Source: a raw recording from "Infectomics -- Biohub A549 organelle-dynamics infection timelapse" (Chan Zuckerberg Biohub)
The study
Live A549 human lung adenocarcinoma cells carrying a fluorescent organelle reporter and a viral-infection sensor are imaged in 3D over time on a label-free and light-sheet microscope (Mantis), uninfected or infected with a flavivirus. With this marker, the conditions filmed are uninfected (well A2, 9 fields) and Zika virus at MOI 5 (well B2, 9 fields).

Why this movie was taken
It is one uninfected control field (no virus or vehicle), part of a collection for comparing organelles with and without infection. Top panel: fluorescence, green = TOMM20 (mitochondria), magenta = mCherry infection sensor. From general knowledge, not the record, such sensors are anchored in the endoplasmic reticulum and move into the nucleus when cut by the viral protease. Bottom panel: label-free phase, same field, one plane. 55 frames, 30 min apart, 3 to 30 h after the other wells were infected; 0.186 µm per pixel. Fluorescence is a projection that may not span the whole cell depth, at gamma 0.7 and fixed contrast; the brightest parts can saturate. Bleaching, drift and focus are uncorrected. Fields of one well may overlap. The field was not chosen for any event.

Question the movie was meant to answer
Without virus, what do the cells, their mitochondria and the sensor signal do over these 27 h?

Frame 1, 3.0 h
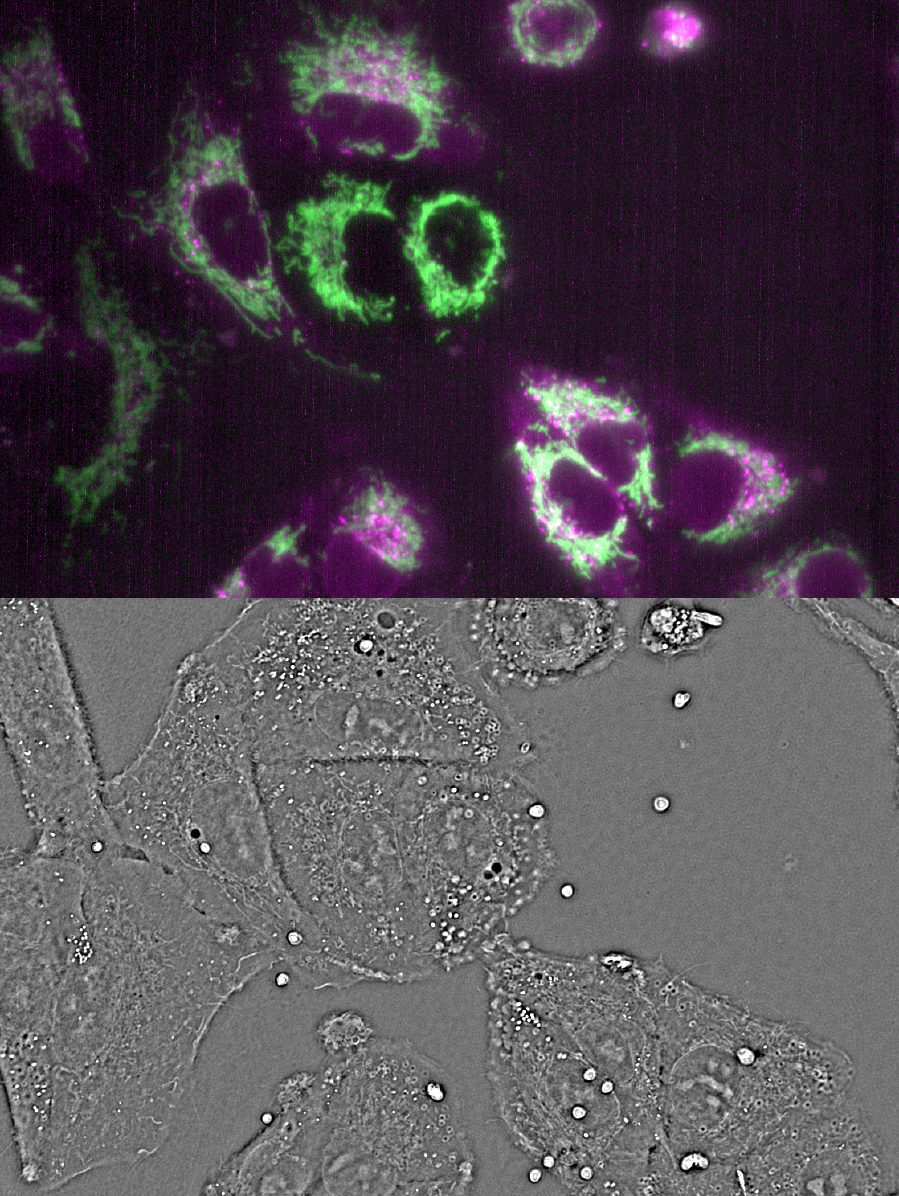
These A549 cells are adherent, migratory lung carcinoma cells that normally keep growing and dividing, and this virus-free well sets the baseline for Zika-infected ones. TOMM20 sits in the outer mitochondrial membrane and reports a network that fusion, fission and microtubule transport keep remodelling. The mCherry sensor, if it follows the usual design, stays on the ER until viral protease releases it to the nucleus, so here any nuclear signal must have another source.

The cells are in interphase, spread in small islands with open substrate beside them, and phase shows intact nuclei with nucleoli. Their mitochondria crowd around the nucleus, with thin tubules reaching outward, as expected of a connected network. Sensor level varies: two neighbours with strong TOMM20 have almost none, perhaps sisters of a non-expressing clone, and so can reveal little about protease activity. Expressing cells carry a cytoplasmic haze plus bright perinuclear puncta, probably lysosomes or autophagosomes, where mCherry resists degradation, though aggregates are possible. Their nuclei also carry a weak haze, which could be ER above and below the nucleus in the projection or some unanchored sensor. One shrunken, granular body with intense mCherry is probably a dead cell or fragment, so some death occurs without virus.

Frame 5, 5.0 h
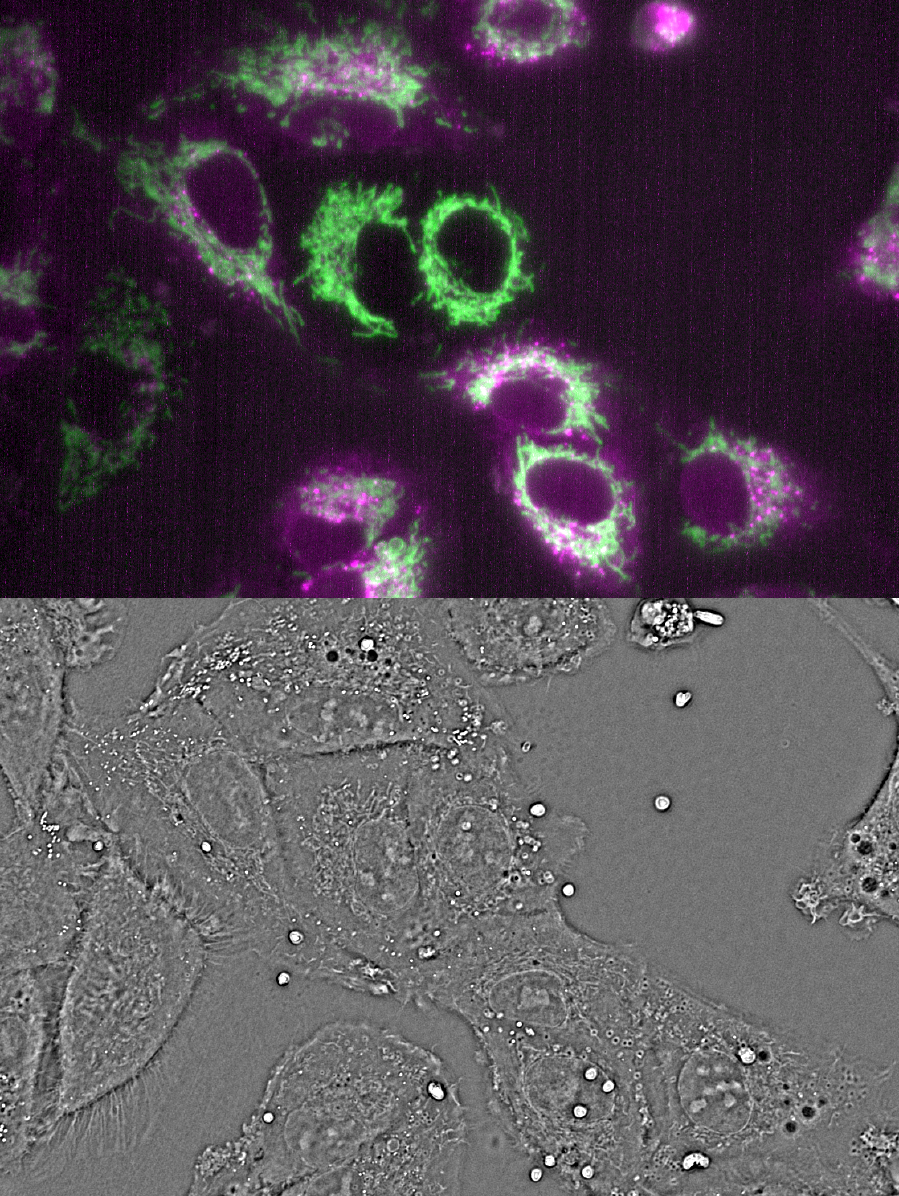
The cells are migrating and rearranging their contacts, with membrane extending at some edges and pulling back at others. The two sensor-bright neighbours loosen: their nuclei, nearly pressed together at 3 h, move apart as the upper cell shifts toward the sensor-poor pair. Ruffles appear in the gap by 4 h, and by 5 h the two islands touch, probably through actin-driven lamellipodia. The broad, TOMM20-dim cell on the opposite side does the reverse: its margin withdraws mostly in the last half hour, leaving a fringe of retraction fibres where adhesions still hold. Its body thickens, its nuclear outline is lost and its TOMM20 is broken into short pieces around a dark centre, so mitotic rounding is more likely than migratory retraction, although no plate or cleft is seen yet.

Mitochondria travel with their cells and remain largely tubular elsewhere. The upper mover's tubules reach toward the new contact, probably along microtubules. One bottom cell shows ring-like TOMM20 outlines from about 4 h, as it comes into view, either looped or swollen mitochondria, so mild local stress is possible. Sensor puncta stay perinuclear and nuclei show no clear gain in mCherry, as expected without viral protease.

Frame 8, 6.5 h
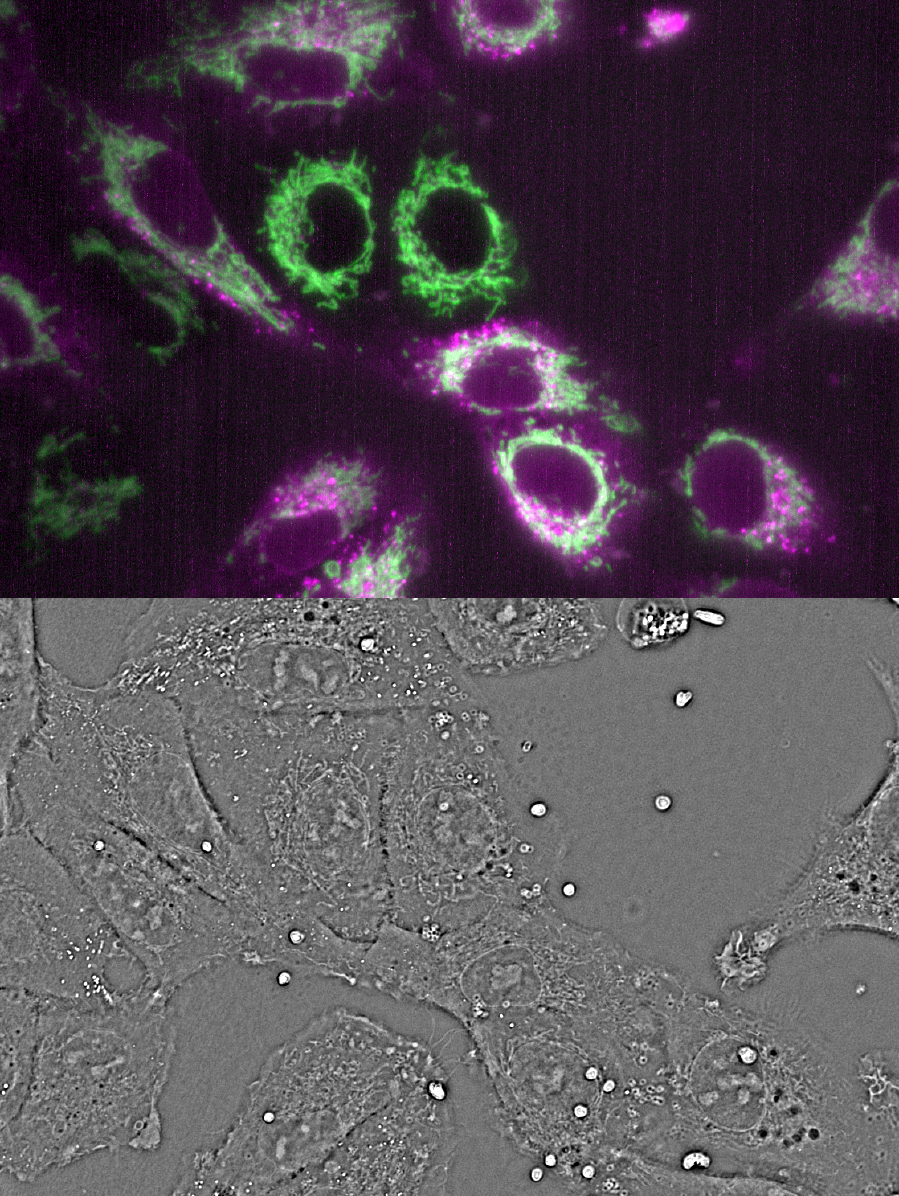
The broad TOMM20-dim cell divides, showing that the cell cycle runs normally without virus. Its single body at 5.0 h has become two compact cells by 5.5 h, separated by a cleft with ruffled edges. They respread quickly by 6.0 h, and by 6.5 h both show nuclei with nucleoli, so nuclear envelopes have probably reformed and rRNA synthesis restarted. The rounding at 5.0 h was therefore mitotic, with the retraction fibres holding the cell's adhesive footprint.

Each daughter inherits a share of the mitochondria. These are small clusters at first, then elongated tubules as the cells flatten, which would fit fusion and microtubule transport resuming after mitosis. One daughter wedges against the elongated sensor-bearing neighbour, whose mitochondria shift to one side of its nucleus.

In the sensor-poor pair, the left cell's mitochondrial crescent closes around its nucleus. The bottom cell's ring-like mitochondria persist, without visible spread to its neighbours. Nuclear sensor stays weak.

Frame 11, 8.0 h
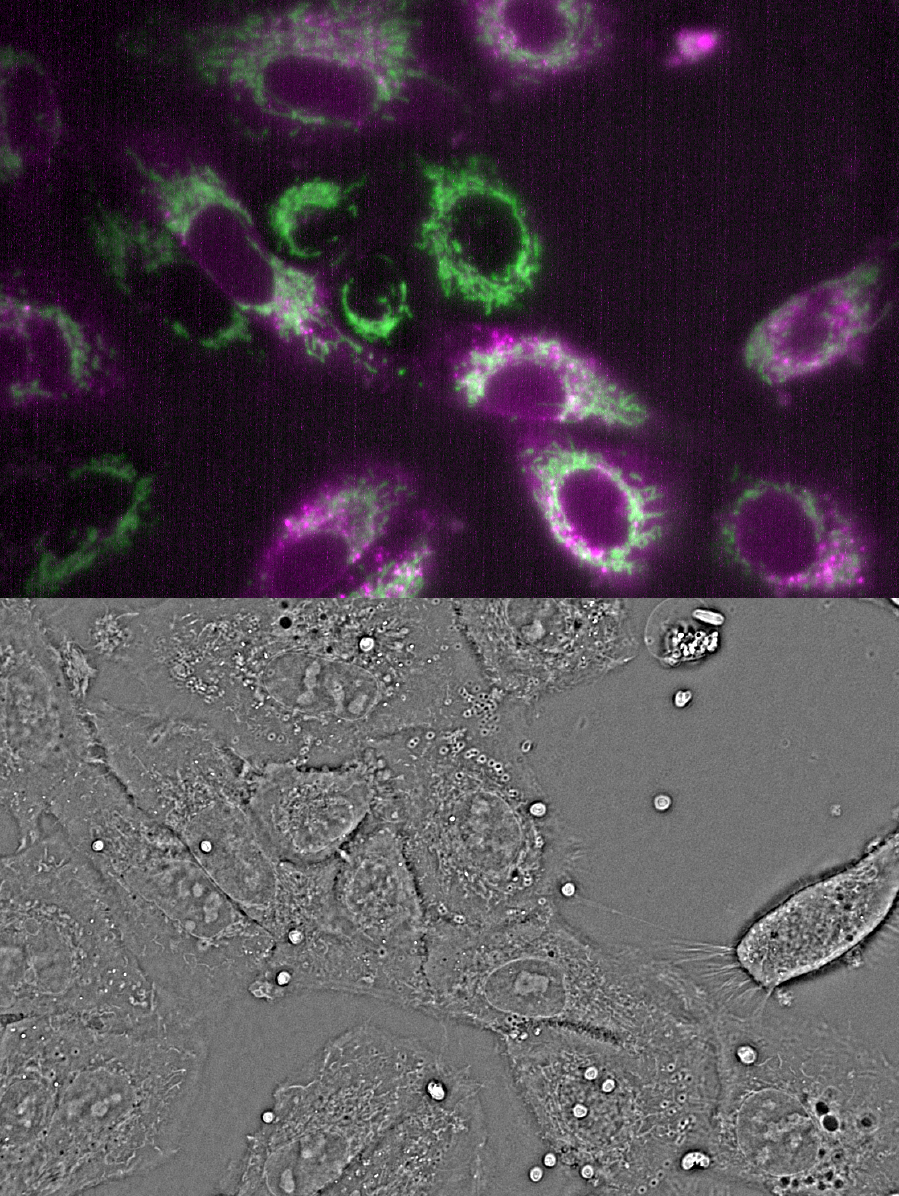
A second cell, the left member of the sensor-poor pair, completes mitosis within about an hour. At 7.0 h it is still flat with tubular mitochondria, but its nucleoli have faded, so it was probably in prophase. By 7.5 h two rounded daughters meet at a cleft, with a bar in the lower one that is probably condensed chromosomes. By 8.0 h both are flattening with nuclei in view, and the mitochondria, split into two clusters, curve around each nucleus on the side away from the sister. Both daughters remain nearly sensor-free, supporting a heritable lack of expression.

The elongated neighbour's nucleus advances toward the daughters and its trailing mitochondrial process shortens, perhaps using space freed by rounding.

The cell across the open substrate extends a long process by 7.5 h, then retracts into a thick body anchored by retraction fibres. This could be migratory recoil or early mitotic rounding. Elsewhere, nuclear sensor remains a weak haze.

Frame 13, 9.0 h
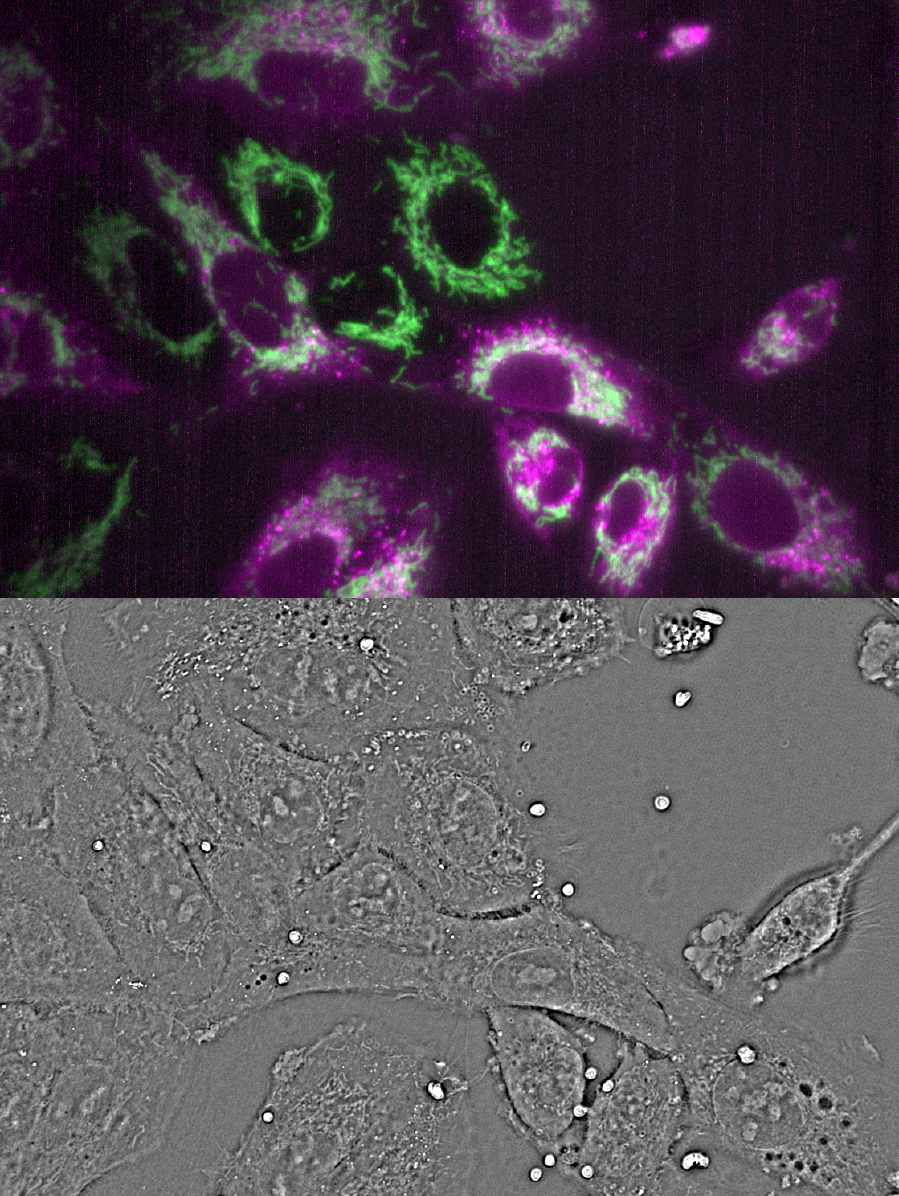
A third cell, the lower of the two sensor-bright neighbours, divides within about an hour. It is flat at 8.0 h; by 8.5 h it has rounded up on retraction fibres, with a central bar-shaped gap empty of TOMM20 and dim in mCherry, probably the metaphase plate seen edge-on and excluding organelles. By 9.0 h two daughters are respreading. Both inherit mitochondria and bright sensor puncta, so expression passes through division. The puncta look more intense and crowd against the nuclei, probably because the cells are still compact, not because of protease activity.

The sensor-poor daughters keep flattening. The upper one's mitochondrial crescent closes into a perinuclear ring, while the lower one sends out longer tubules.

The cell across the open substrate rounds to the field's edge by 8.5 h, then reappears smaller and spindle-shaped, blebbing at one end and trailing a process out of view. It may be one daughter of a division partly off-field, though recoil without division remains possible.

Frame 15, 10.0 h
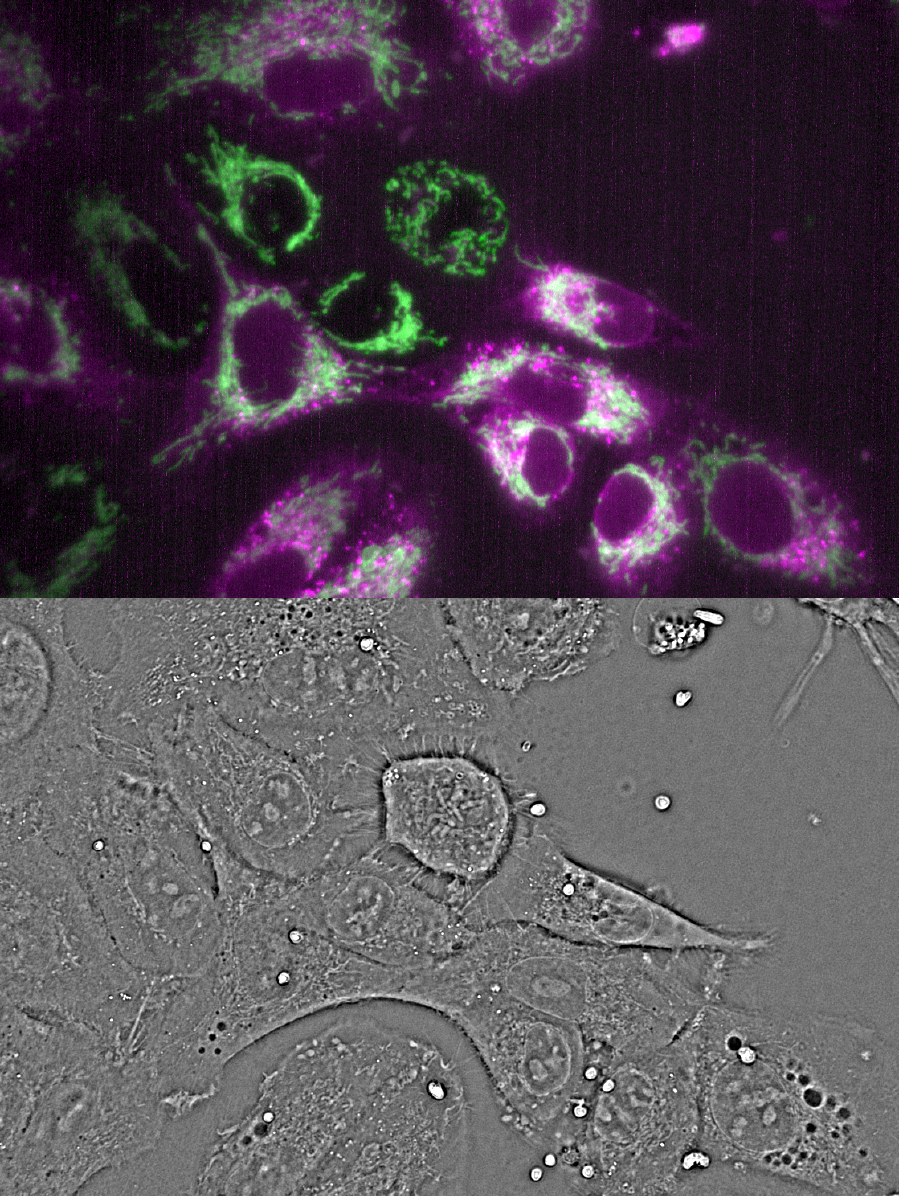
The right member of the sensor-poor pair enters mitosis, the fourth cell here to divide or begin dividing. At 9.5 h it is still flat, its mitochondria ringing the nucleus. By 10.0 h it has rounded on retraction fibres, its nuclear outline is lost among thread-like structures, probably condensing chromosomes, and short TOMM20 segments scatter through the cell. In other mammalian cells, CDK1-driven Drp1 fission does this, helping share mitochondria between daughters (reviewed in PMC11977278).

The spindle-shaped cell covers roughly 35 µm in the hour and joins the island. At 9.5 h a thin tether still links it to a cell at the field's edge; by 10.0 h this link is gone and the cell is flattening. This favours my guess that they are sisters joined by a bridge, though a retraction tail is possible.

The third division's daughters have flattened, with nucleoli visible and sensor puncta now beside rather than over their nuclei, supporting compaction as the earlier cause. Nuclear haze persists without clear accumulation.

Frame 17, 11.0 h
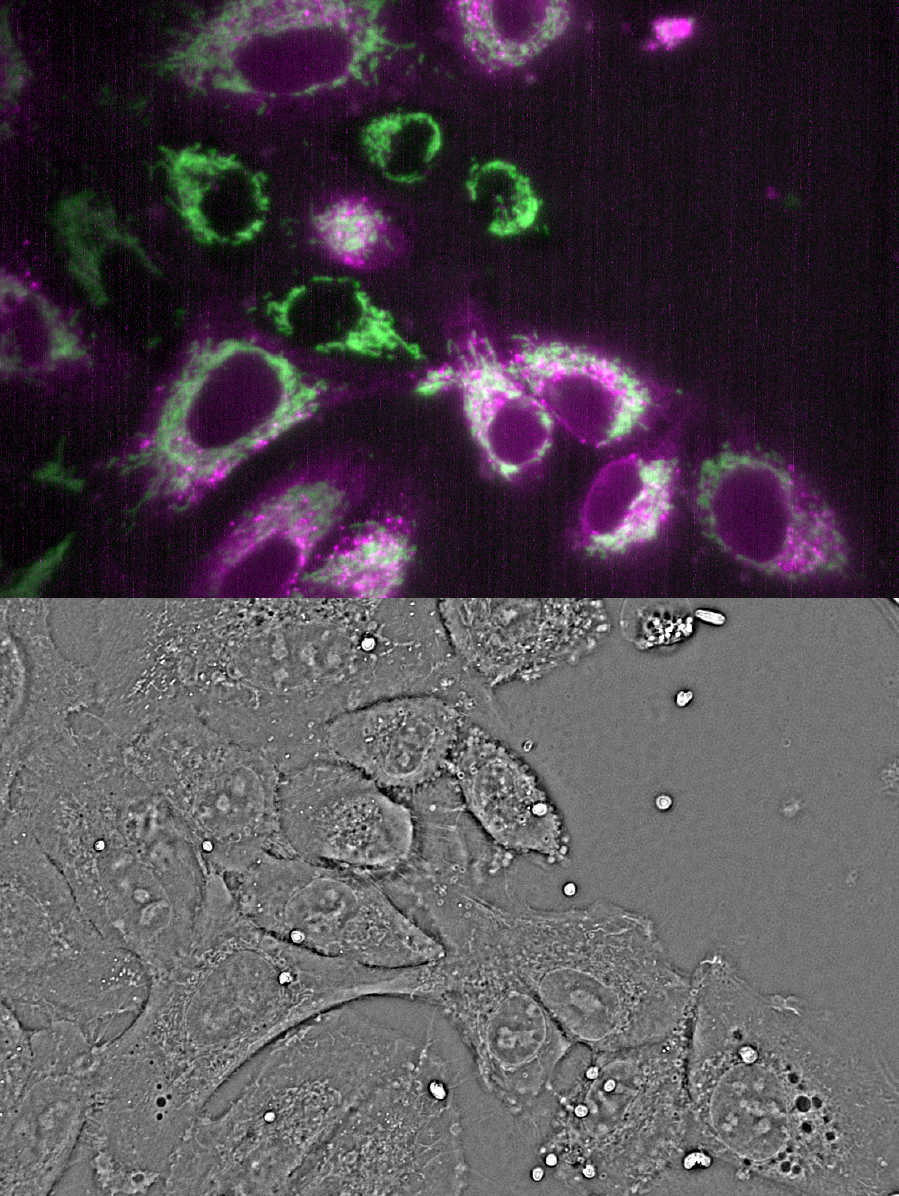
The right member of the sensor-poor pair finishes dividing. By 10.5 h two rounded daughters are separated by a cleft, and by 11.0 h both are elongating with nucleoli visible, one still blebbing at its margin. Their mitochondria go from scattered short pieces to denser crescents around each nucleus. This suggests gathering along interphase microtubules, with some re-fusion likely but not resolved. The sensor stays nearly absent in both, as in the other pair's daughters.

The spindle-shaped cell moves about 45 µm further into the island, entering the gap beneath the new daughters. At 10.5 h it pulls a long, thin tail behind it. By 11.0 h the tail has gone and its rounded rear leaves retraction fibres, consistent with actomyosin contraction releasing rear adhesions. Its mitochondria lead and its nucleus trails. The sensor-bright neighbours extend a lamella and a fan of mitochondria toward the space it left, perhaps because contact inhibition eased.

Nuclear mCherry remains a weak haze, even in these dividing and migrating cells.

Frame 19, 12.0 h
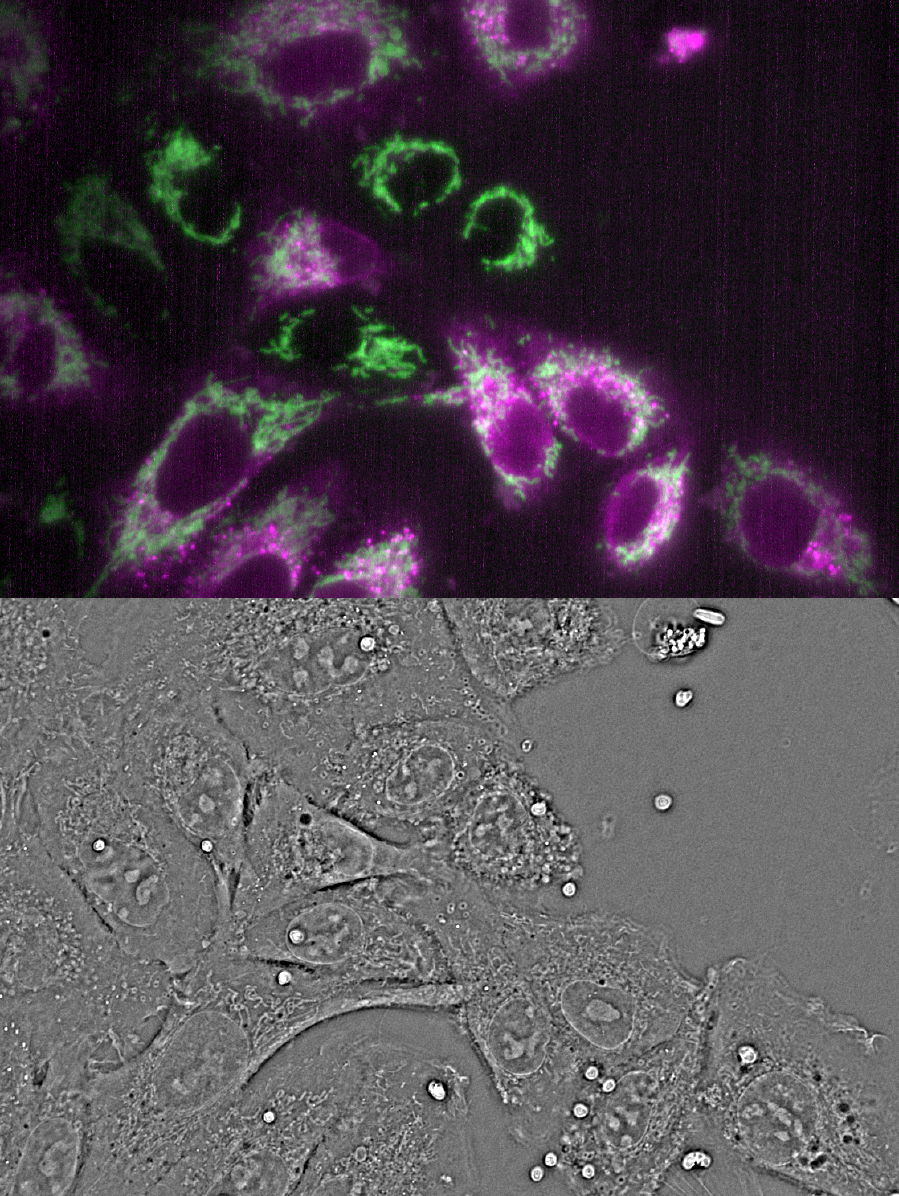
The spindle-shaped migrant slows inside the island, from over 20 µm per half hour to less than 10 µm. It is compact at 11.5 h, then spreads by 12.0 h into a wedge with a tapered end, its mitochondria still leading and its nucleus now distinct behind them. Crowding by neighbours probably limits its advance. The newest sensor-poor daughters finish flattening, their mitochondrial crescents widening around nuclei with clear nucleoli.

Mitochondria also enter the slender process between the elongated cell and a sensor-bright neighbour, lining up almost single file, as expected from transport along bundled microtubules; transfer between cells cannot be judged. In the lower sensor-poor daughter, the perinuclear ring opens into two groups flanking the nucleus.

That sensor-bright neighbour shows about a quarter more mCherry over its nucleus at 11.5 and 12.0 h than at 11.0 h, while its cytoplasm brightens by about a tenth. Its nucleoli persist, so envelope breakdown is unlikely. Thickening as it elongates, overlying ER or puncta, or leaked sensor could explain this without protease, so a modest nuclear rise alone is an imperfect infection readout.

